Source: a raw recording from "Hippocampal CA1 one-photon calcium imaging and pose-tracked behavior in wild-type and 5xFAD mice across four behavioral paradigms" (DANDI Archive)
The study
An open collection of 201 sessions from 47 freely moving mice in three open-field paradigms and a contextual fear task, made for asking how CA1 cells represent place, movement, objects and context across days, genotypes and treatments (saline or MK-801).

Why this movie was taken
It is one control recording of many, not chosen for its content. Wild-type female F30, 11 months, explores a round 98 cm arena on day 3 of 3, one day after saline; no injection today. GCaMP6s in dorsal CA1, seen through a GRIN lens, brightens as calcium rises in active neurons. Left: fluorescence, fixed contrast. Right: local dF/F above each pixel's 30th percentile, diffuse background removed, black 0 to white +19.9%; field-wide changes show only on the left. The clip is 59.43 s from 438 s into the session, 178 frames about 0.33 s apart, each averaging 10 motion-corrected, lossy-compressed frames. Pixels 2.47 µm. Behaviour is not shown: speed averages 2-13 cm/s until 44 s, then 1-3 cm/s; middle zone mostly 30.9-43.0 s, otherwise by the wall; auto-scored rearing 10.5-11.7 s, in bouts from 35.8 s, and 43.2-59.4 s.

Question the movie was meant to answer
Which parts of the field brighten, when, and does this vary with movement, rearing or arena zone?

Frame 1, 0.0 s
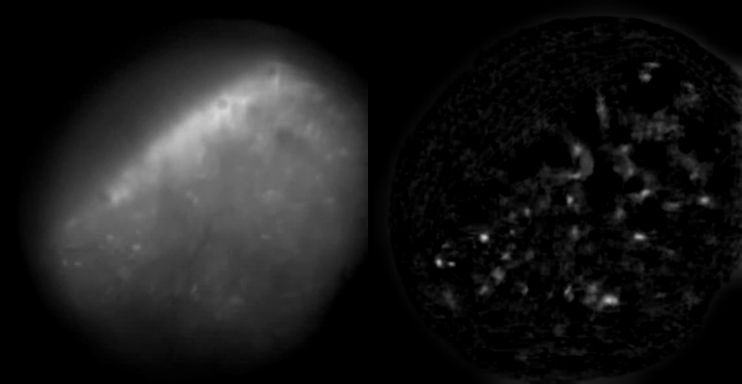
The CA1 network is sparsely active as this wild-type mouse moves near the arena wall: a scattering of compact spots, each roughly the size of a cell body, stands above its own baseline while most of the field stays near baseline. The spots are most likely pyramidal neurons, CA1's principal output cells, which receive input from CA3 and entorhinal cortex. When such a cell fires, especially in a burst, calcium enters through voltage-gated channels and GCaMP6s brightens; because the indicator decays over a second or so, each spot reports recent spiking rather than single spikes.

In other work, many CA1 cells fire only in particular places, so movement recruits changing small groups, while immobility can bring synchronous bursts during sharp-wave ripples. This recording asks whether such changes follow movement, rearing or arena zone.

Active spots are commonest away from the bright band in raw fluorescence, which probably reflects dense expression or out-of-focus tissue and is not itself evidence of firing. The wider, curved patches beside that band are too large for single somata; they may be neuropil, blurred deeper cells, or vessel edges and residual motion. One frame cannot show which signals are rising or falling.

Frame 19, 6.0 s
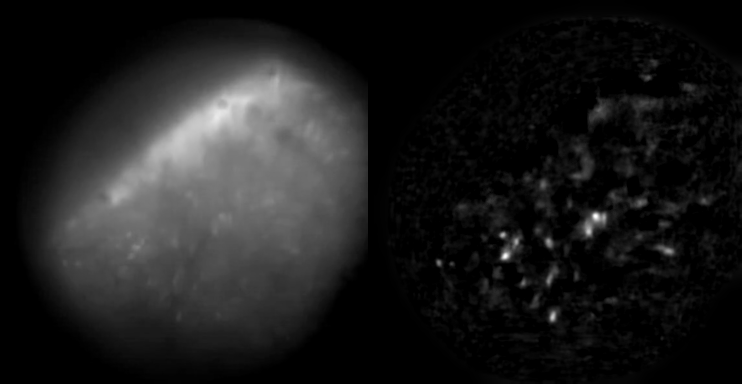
The CA1 network hands activity from one small group of cells to another within six seconds, while the mouse is still moving near the wall. Of the cells bright at the start, one group far from the bright band halves in about three seconds, whereas the brightest compact cell dims over five to six, consistent with firing that stops or tapers while GCaMP6s decays. Meanwhile several neighbouring cells beside that cell come on from about 2 s, and the brightest of them is lit by 3.4 s and stays so to 6 s. This outlasts a single brief transient and suggests repeated firing. A mid-field cell joins by 4 s, and by 6 s adjacent spots there are bright too.

The compact cells start at separate times, as place cells would as the animal runs through successive fields, but one pass without its path cannot show that. There is also a shared change: raw fluorescence over the whole field climbs about 7% from 4.7 to 6.0 s, after mean speed rises from 3 to 8 cm/s. Pooled calcium in neuropil and unresolved cells could cause this, as could blood volume or focus.

The curved patch by the band barely changes until it dims at 6 s, weakening a spiking explanation; the new straight-edged patch there is probably residual motion or compression.

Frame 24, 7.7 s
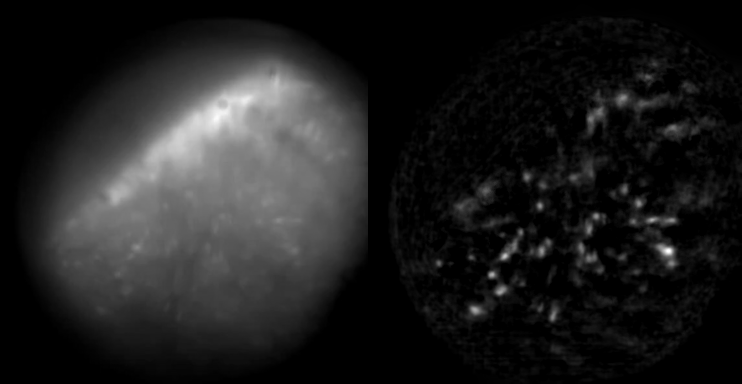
CA1 activity moves from a few strong cells to a larger, more scattered set, as one group's calcium declines while others begin firing. The mid-field cluster fades steadily from about 6.7 s, and the group near the band's lower end and the lone cell at the lower edge also dim. This gradual loss fits GCaMP6s clearing after spiking slows.

Meanwhile, a short row of cells below that second group appears faintly at 6.7 s and strengthens through 7.7 s, and several moderate spots emerge mid-field, so the number of clearly active sources nearly doubles. A cell on the opposite side, already active, brightens again at 7.7 s, probably from renewed firing. These onsets spread over about a second, so they look more like overlapping recruitment during movement than one synchronous burst, although 0.33 s averaging would blur rapid sequences.

Raw fluorescence across the field rises a further 5-6% over the same time, so diffuse signal, probably from neuropil and unresolved cells, grows along with the resolved ones.

The thin streak appearing at 7.4 s could be a process or aligned cells, but residual motion is possible. The straight-edged patch breaks up, supporting compression for its outline.

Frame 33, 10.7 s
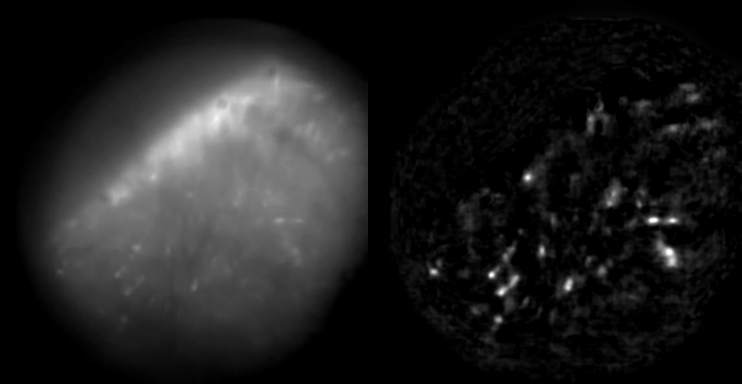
CA1 concentrates its activity into fewer, stronger sources over these three seconds, as many of the moderate mid-field cells lose calcium while a few others keep firing or start. The thin streak now looks more like neural activity than motion: one part strengthens by 8.7 s, its neighbour catches up by 10.7 s, and both stay fixed in place, suggesting aligned cells or parts of one process. Beside it, calcium spreads within an already active group to an adjoining spot.

A cell at the bright band's edge rises by 9.4 s and is fading by 10.7 s, while a lower mid-field cell emerges only at 10.1 s and strengthens. The broad, soft patch appearing by 9.4 s is probably a cell or neuropil out of focus.

Most of these onsets precede rearing, scored from 10.5 s, so rearing cannot have triggered them. The arch that sharpens around a dark spot in the band at 10.7 s may be residual motion as posture changes.

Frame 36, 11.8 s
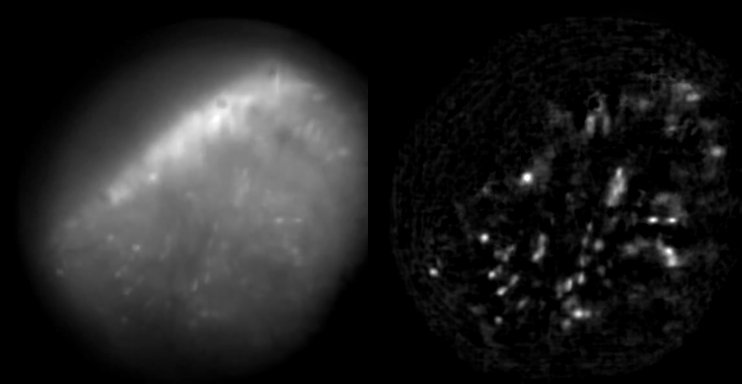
The CA1 network widens its active set again during the scored rear, adding cells while part of the older group loses calcium. Near the band's lower end, a compact cell that was among the brightest at 0 s is barely visible at 11.4 s and bright at 11.8 s; cells near the lower edge begin at 11.4 s and strengthen. Such rapid rises in fixed, soma-sized spots fit new spiking. The older lower cluster dims gradually, as expected when firing slows. The cell at the bright band's edge climbs again, so the fading noted at 10.7 s was only a brief dip, and renewed firing is likely.

Raw fluorescence over the whole field also jumps by about 7%, although the mouse averages only 4 cm/s. Diffuse calcium in neuropil or unresolved cells may rise with the rear; blood volume or a focus change with posture could do the same.

The elongated mid-field patches and a chain of small spots strengthen together by 11.4 s. Sideways tissue displacement is only about 1 µm, too little to create them, so active cells or processes are likelier. These onsets fall within the rear, but one bout cannot separate rearing from place, and older activity persists through it.

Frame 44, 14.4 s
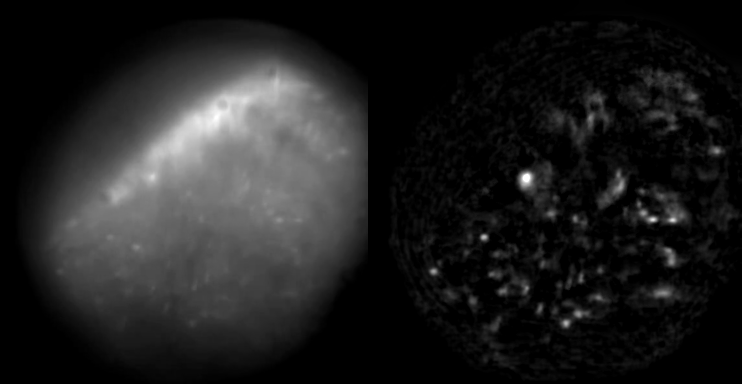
CA1 activity contracts in the mid-field after the scored rear ends, while one cell keeps firing and a new local group joins. The cell at the bright band's edge strengthens further from 11.8 to 14.4 s; a rise this prolonged fits repeated spiking outpacing calcium clearance and GCaMP6s decay. Its core widens partly because the display saturates, and the faint halo is probably scattered light or out-of-focus neuropil.

The slanted spots and the smaller elongated patch fade gradually over about two seconds, as expected when firing slows. The larger patch also dims, but it changes shape by 12.8 s, which keeps a second overlapping source possible.

The paired spots of the streak persist, and compact cells next to them emerge around 13.4 s and are clear by 14.1 s. A soft source toward the lower side also strengthens from 12.8 s. Turnover among small groups thus continues after rearing, possibly tied to place.

The diffuse signal outlasts the rear: raw fluorescence across the field peaks at 13.1 s, about 10% above its level when rearing began, then falls 7% by 14.4 s. This slow swell is not a synchronous burst, and neuropil calcium, blood volume or focus could each contribute.

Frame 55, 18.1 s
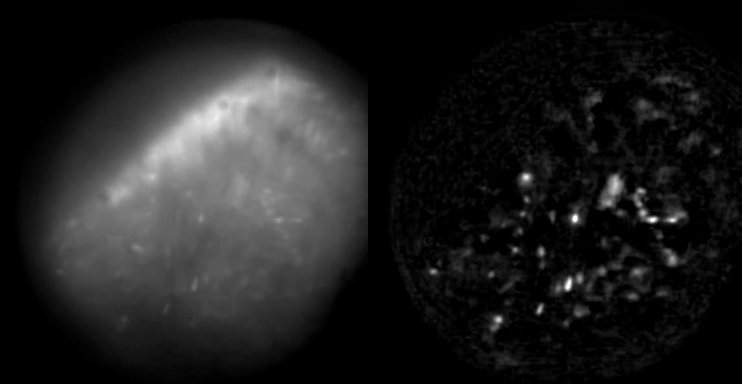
The CA1 network hands its strongest activity to a new set of mid-field and lower-field cells, without rearing and with the mouse still near the wall. The cell at the bright band's edge passes its peak by about 15 s and dims over three seconds, as expected if spiking has tapered off while calcium is cleared. Older spots near the band's lower end and the soft lower source also fade.

Recruitment is staggered: a central cell appears at 16.1 s, is bright by 16.8 s and stays so, suggesting continued firing. A pair below the band's lower end emerges from 16.5-16.8 s. A narrow lower cell that had been active at 10-12 s returns by 17.1 s, with fainter neighbours joining by 18.1 s. Sequential place-cell activity could produce this order, as could changing speed or heading.

The streak's paired spots brighten together to about 16.8 s, then weaken slightly as the adjoining chain strengthens. The large elongated patch dims at 15.1 s, then returns broader and persists, which favours overlapping out-of-focus cells or neuropil over brief motion.

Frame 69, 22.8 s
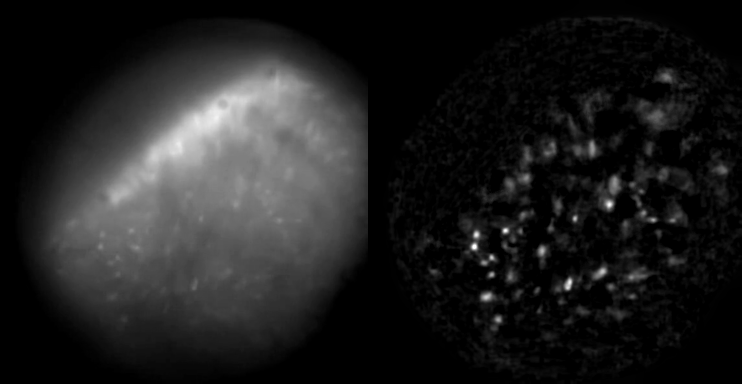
CA1 recruits a local group of neurons near the band's lower end, first together and then one after another, while the previously dominant central cell falls quiet. At 18.5 s about nine sources brighten within a single 0.33 s step, most of them in this group or between it and the mid-field, with single ones on the far side and in the band. This is more coincidence than independent timing would give, and the step is far too large for the small tissue displacement, so a shared burst of input is likely. In other work CA1 pyramidal cells fire in synchronous ensembles during locomotion as well as rest [PMC12517686]. Some of these sources halve within one to two seconds.

Later onsets are staggered: a cell just below joins by 19.8 s and others by 21-22 s, and two neighbours brighten sharply by 22.8 s, when another below is also bright. Several show in raw fluorescence too, supporting true calcium rises. Successive place fields could explain this order, but nearby CA1 place cells showed no similarity of fields in freely moving mice [PMC12933062], so shared input or local focus may explain the clustering.

The central cell dims gradually after about 20 s. A compact cell at the large patch's lower end outshines it, supporting overlapping sources. No rearing or zone change accompanies this.

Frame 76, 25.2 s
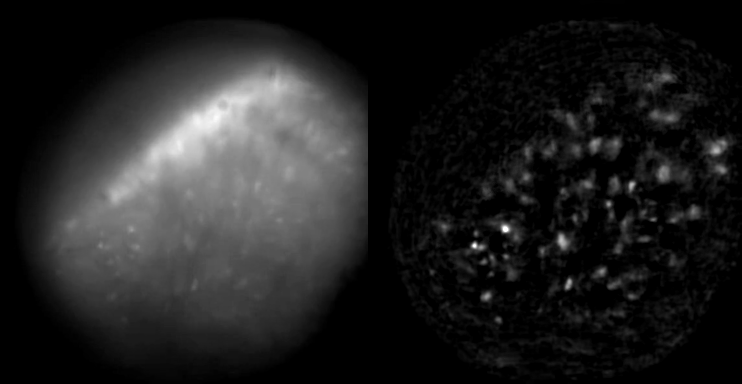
CA1 shifts its activity from the group near the band's lower end toward mid-field cells and cells at the opposite edge, with the mouse still near the wall and no rearing scored. In the lower-end group, the upper of the two brightest cells fades by about 24.8 s while its partner persists. A nearby cell strengthens from 24.2 s to become one of the brightest, so these neighbours share a region but not a firing time. That weakens a single shared drive or focus change as the whole explanation for their clustering.

Mid-field, a compact cell beside the large patch rises from 23.2 s, peaks around 23.5-24.2 s and then declines, resembling a brief burst followed by calcium clearance. Another appears by 24.2 s and stays bright, suggesting continued spiking. The far-edge cells climb over the last second, and a rounder, softer source emerges at 24.8 s, probably a cell slightly out of focus. The large patch and streak weaken. This is again staggered turnover, compatible with place coding but not proof of it.

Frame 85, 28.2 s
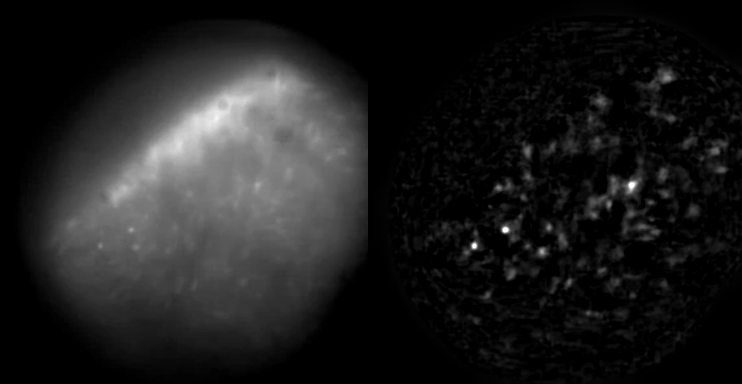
CA1 narrows its strongest activity to three compact cells as the mouse nears the end of this wall-zone stretch. A mid-field cell, modest at 25.2 s, climbs almost continuously to 28.2 s and also stands out in raw fluorescence. This sustained rise suggests repeated spiking that adds calcium faster than it is cleared. Two cells near the band's lower end stay active. One never clearly fades; the other dips around 25.5-26.2 s and recovers by 26.9 s, probably through renewed firing.

Many others fall quiet: the far-edge cells and the rounder soft source decline gradually, as does a bright lower mid-field cell. A neighbour of that last cell rises by 26.9 s and weakens by 28.2 s, so nearby cells again follow separate time courses.

The ring-like patch beside the band at 27.2-27.5 s is too broad for one soma and may be neuropil or tissue shift. Dark spots in the band sharpen at 28.2 s, so a slight focus change could contribute to the late dimming of soft sources. No rearing or zone change explains this turnover.

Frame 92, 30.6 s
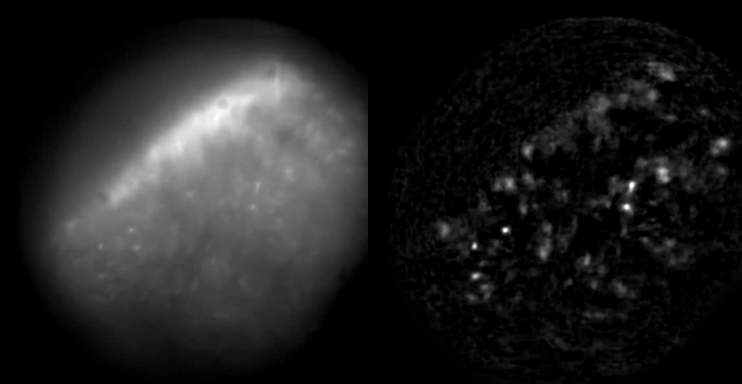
CA1 begins a network-wide rise just before the mouse is scored as entering the middle zone at 30.9 s, while recruiting a new, scattered set of cells. Raw fluorescence over the whole field reaches a low at about 29.5 s and then gains 5% by 30.6 s, as mean speed goes from 3 to 7 cm/s. Pooled calcium in neuropil and out-of-focus cells is the likely source of this and of the diffuse glow along the band, though blood volume or focus could contribute.

A compact cell directly below the dominant mid-field neuron is faint at 28.9 s, bright by 29.5 s and still bright at 30.6 s. It also stands out in raw fluorescence, so a true calcium rise from repeated spiking is likely. Its upper neighbour stays active, while the two persistent cells near the band's lower end weaken slightly. Below them, another compact cell emerges from 30.2 s, and a far-edge cell brightens again.

Several softer sources, including a mid-field elongated patch, appear together between 28.9 and 29.5 s. Shared recruitment could explain this, but so could a small focus shift.

These onsets precede the zone boundary and no rearing is scored; faster running, position and heading cannot yet be told apart.

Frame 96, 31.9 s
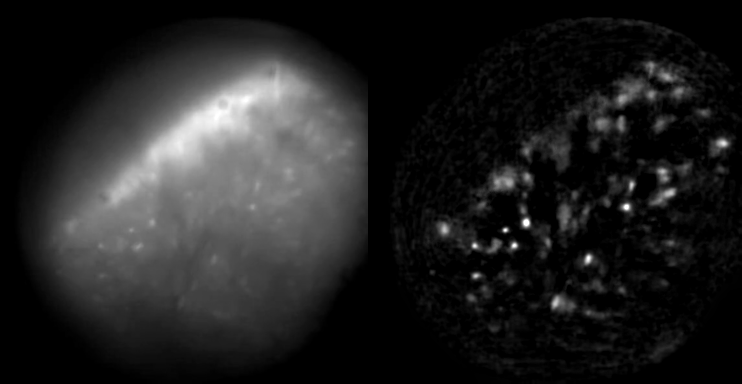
CA1 switches on a large set of cells as the mouse enters the middle zone, while a few of those active near the wall lose calcium. Within the group near the band's lower end, one cell is faint at 30.9 s and bright by 31.2 s. Another, nearer mid-field, appears at 31.2 s and is among the brightest by 31.6 s. Both also show in raw fluorescence, supporting rapid spiking. Of their two long-active neighbours, one weakens while the other holds, so neighbouring cells again follow separate courses.

A lower mid-field cell strengthens more gradually to 31.9 s, and a softer source near the lower edge follows a similar course. In the dominant mid-field pair, the upper cell declines while the lower one stays active.

The gain far exceeds the loss: from 30.6 to 31.9 s the clearly brightened area more than doubles, spread over the band, the far side and the lower end, and raw fluorescence gains another 4%. Place cells with fields near the boundary could contribute, but so wide a rise also fits a change of state as the mouse speeds up, and a single crossing cannot separate position from speed or heading.

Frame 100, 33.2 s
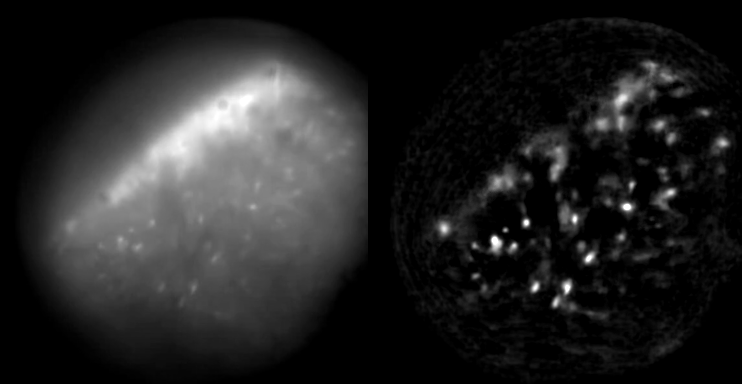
CA1 keeps adding active cells as the mouse runs through the middle zone at about 11 cm/s, and the network as a whole brightens. In the group near the band's lower end, a source that was a dim patch at 31.9 s is near the display limit by 32.6 s and stays bright, while its small neighbours weaken. Two cells that had been active by the wall return: a lower-field cell, faint at 32.2 s and bright by 32.6 s, and a compact cell on the flank of the elongated mid-field patch, which climbs to 33.2 s. Another lower-field cell becomes bright only at 33.2 s. All four stand out in raw fluorescence, so spiking is likely.

These individual onsets spread over about a second, as successive place fields would give, and the returning cells show that the middle zone is not the only place they fire. Yet the clearly brightened area grows by about 70% and raw fluorescence by nearly 4%, on the band and far side too, so speed or a shared state change probably adds to place. No rearing is scored.

The hook-shaped patch sharpening along the band is too broad for one soma and may be neuropil or deeper cells.

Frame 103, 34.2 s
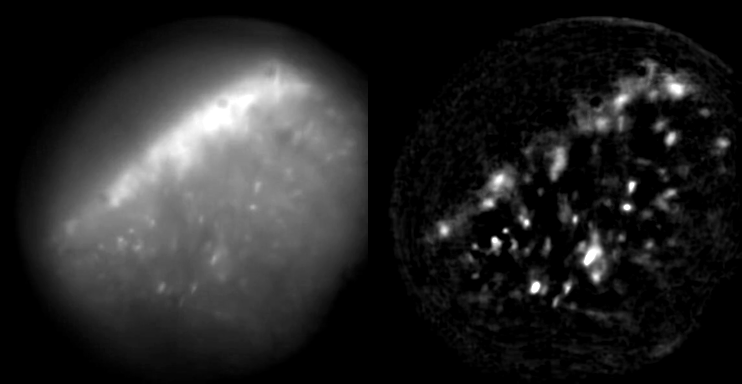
CA1 reaches its widest activity so far, with the mouse running fast (11-13 cm/s) in the middle zone. The clearly brightened area is more than ten times that at 28.9 s, and raw fluorescence across the field is about 18% above its 29.5 s low. Such a build-up over several seconds is not a single burst; many cells, with neuropil and deeper cells behind them, are probably active together, although blood volume or focus may add to the diffuse part.

The lower mid-field neuron strengthens further and also brightens in raw fluorescence, so repeated spiking is likely. From 33.6 s a glow spreads around it, and a separate spot below becomes clear by 33.9 s and brighter by 34.2 s, so neighbouring or deeper cells or dendrites have probably joined. In the dominant mid-field pair, the upper cell brightens again by 33.9 s. Of two lower-field cells, one strengthens while the other fades.

The band brightens most in area, and a broad source at its end opposite the lower group saturates the display between 33.9 and 34.2 s. Landmarks in the band move by less than half a micrometre, so sideways tissue shift cannot explain this. These changes precede the rearing scored from 35.8 s.

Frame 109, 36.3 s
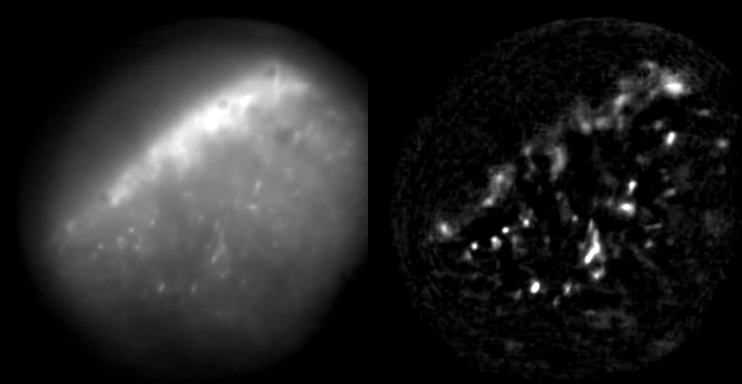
CA1 activity peaks and begins to fall before the mouse rears at 35.8 s, close to the moment it is scored back by the wall (35.7 s). The area of strongest local brightening is greatest at 34.9 s and raw fluorescence at 35.3 s, about 21% above the 29.5 s low. By 36.3 s that strongest area has nearly halved. The peak matches the fastest running, about 13 cm/s, so the decline fits slowing at least as well as rearing, and no new burst marks the rear.

Individual cells still join. Near the band's lower end, two cells that were active by the wall brighten again, one by 34.9 s and a more peripheral one by 35.6 s. Both stand out in raw fluorescence, consistent with renewed spiking, while the formerly saturated source beside them dims. The lower cell of the dominant mid-field pair expands sideways from 35.3 s as its upper partner weakens slightly; scattered light or an adjoining cell could cause this.

Around the lower mid-field neuron, the broad glow resolves into a narrow upward extension and a loop below. A calcium-filled dendrite becomes plausible, though aligned cells or a vessel edge remain possible. Soft sources along the band fade gradually.

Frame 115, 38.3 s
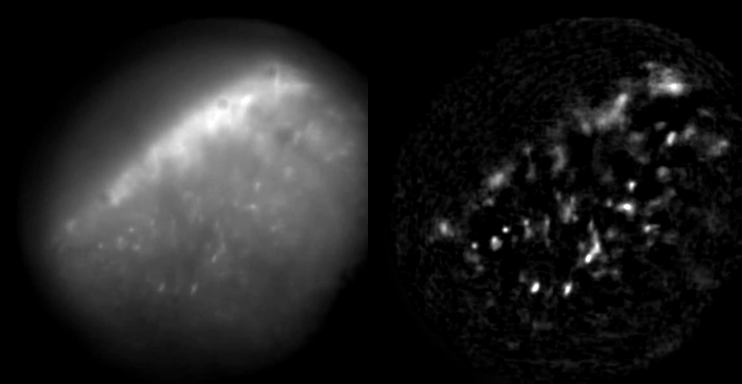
CA1 keeps many of its active cells going through the first rearing bouts, by the wall until 36.7 s and then back in the middle zone, while the network as a whole subsides. Raw fluorescence across the field falls about 6% as mean speed drops to 8 cm/s, so rearing in these bouts does not bring a network-wide rise.

A few neurons join at separate times. In the lower field, the long-active cell stays bright and its neighbour, weaker at 36.3 s, brightens by 37.3 s and stands out in raw fluorescence at 38.3 s, so new spiking is likely. A cell to the far side of the dominant mid-field pair rises from 36.6 s, is brightest around 37.3-37.9 s and weakens slightly. The small spot beside the pair's lower cell separates from it by 36.9 s and then fades, favouring an adjoining cell over scattered light.

The loop below the lower mid-field neuron dims within a second while the upward extension persists, which suggests the loop is a separate source rather than part of one process.

From 37.6 s, broad soft patches strengthen by the band and emerge mid-field, with a rounder one at 38.3 s. Deeper cells or neuropil could be active, but a focus shift during rearing is also plausible.

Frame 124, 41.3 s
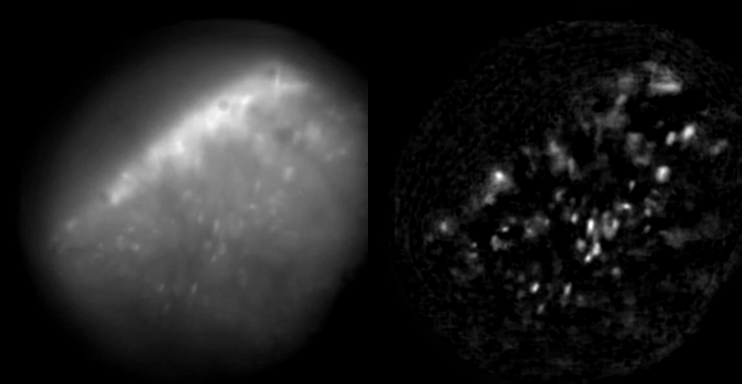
CA1 passes activity from its long-active middle-zone cells to new mid-field and band-edge cells, late in this zone visit and within the period of scored rearing bouts. The dominant mid-field pair, the group near the band's lower end and the two lower-field cells all dim gradually, as expected when firing slows. Meanwhile a cell at the band's edge grows from a soft patch into a compact bright source by 40.3 s and stays lit, consistent with repeated spiking.

Around the lower mid-field neuron, the upward extension fades by about 40 s. A separate compact spot near its former path then brightens sharply by 41.3 s, beside a curved cluster building from 40.3 s. Both show in raw fluorescence. This weakens the dendrite reading from 36.3 s and favours aligned, overlapping cells.

The rounder soft source toward the far side brightens and sharpens at 41.3 s, so it is probably a neuron. These staggered onsets fit place coding, but rearing, heading and slight focus shifts remain possible influences.

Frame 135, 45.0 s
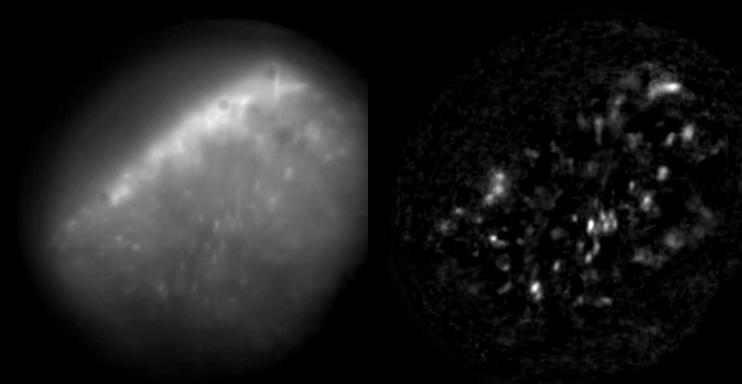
CA1 keeps a compact mid-field core active while its other members turn over, as the mouse returns to the wall zone at 43.0 s, rears and slows. The bright cell in this core stays lit throughout, suggesting continued firing. The curved cluster beside it resolves into several soma-sized spots by 43.6 s, supporting overlapping cells. The hook below and the far-side neuron dim gradually, as expected when spiking slows.

At the band's edge, the leading cell weakens while a neighbour brightens by 43.0 s. A cell below the far-side neuron becomes clear by 44.0 s, as does one near the band's lower end. A lower-field cell that had faded brightens sharply by 45.0 s, probably through renewed firing.

No field-wide burst marks rearing. Instead, raw fluorescence across the field falls about 4% from 43.3 to 45.0 s as the mouse slows from 10 to 2 cm/s, so diffuse signal drops while the core persists. The bar that brightens along the band at 42.6 s lies where a strong source lit up at 34.2 s, and tissue displacement is far too small to cause it, so it is probably renewed activity of out-of-focus cells or neuropil.

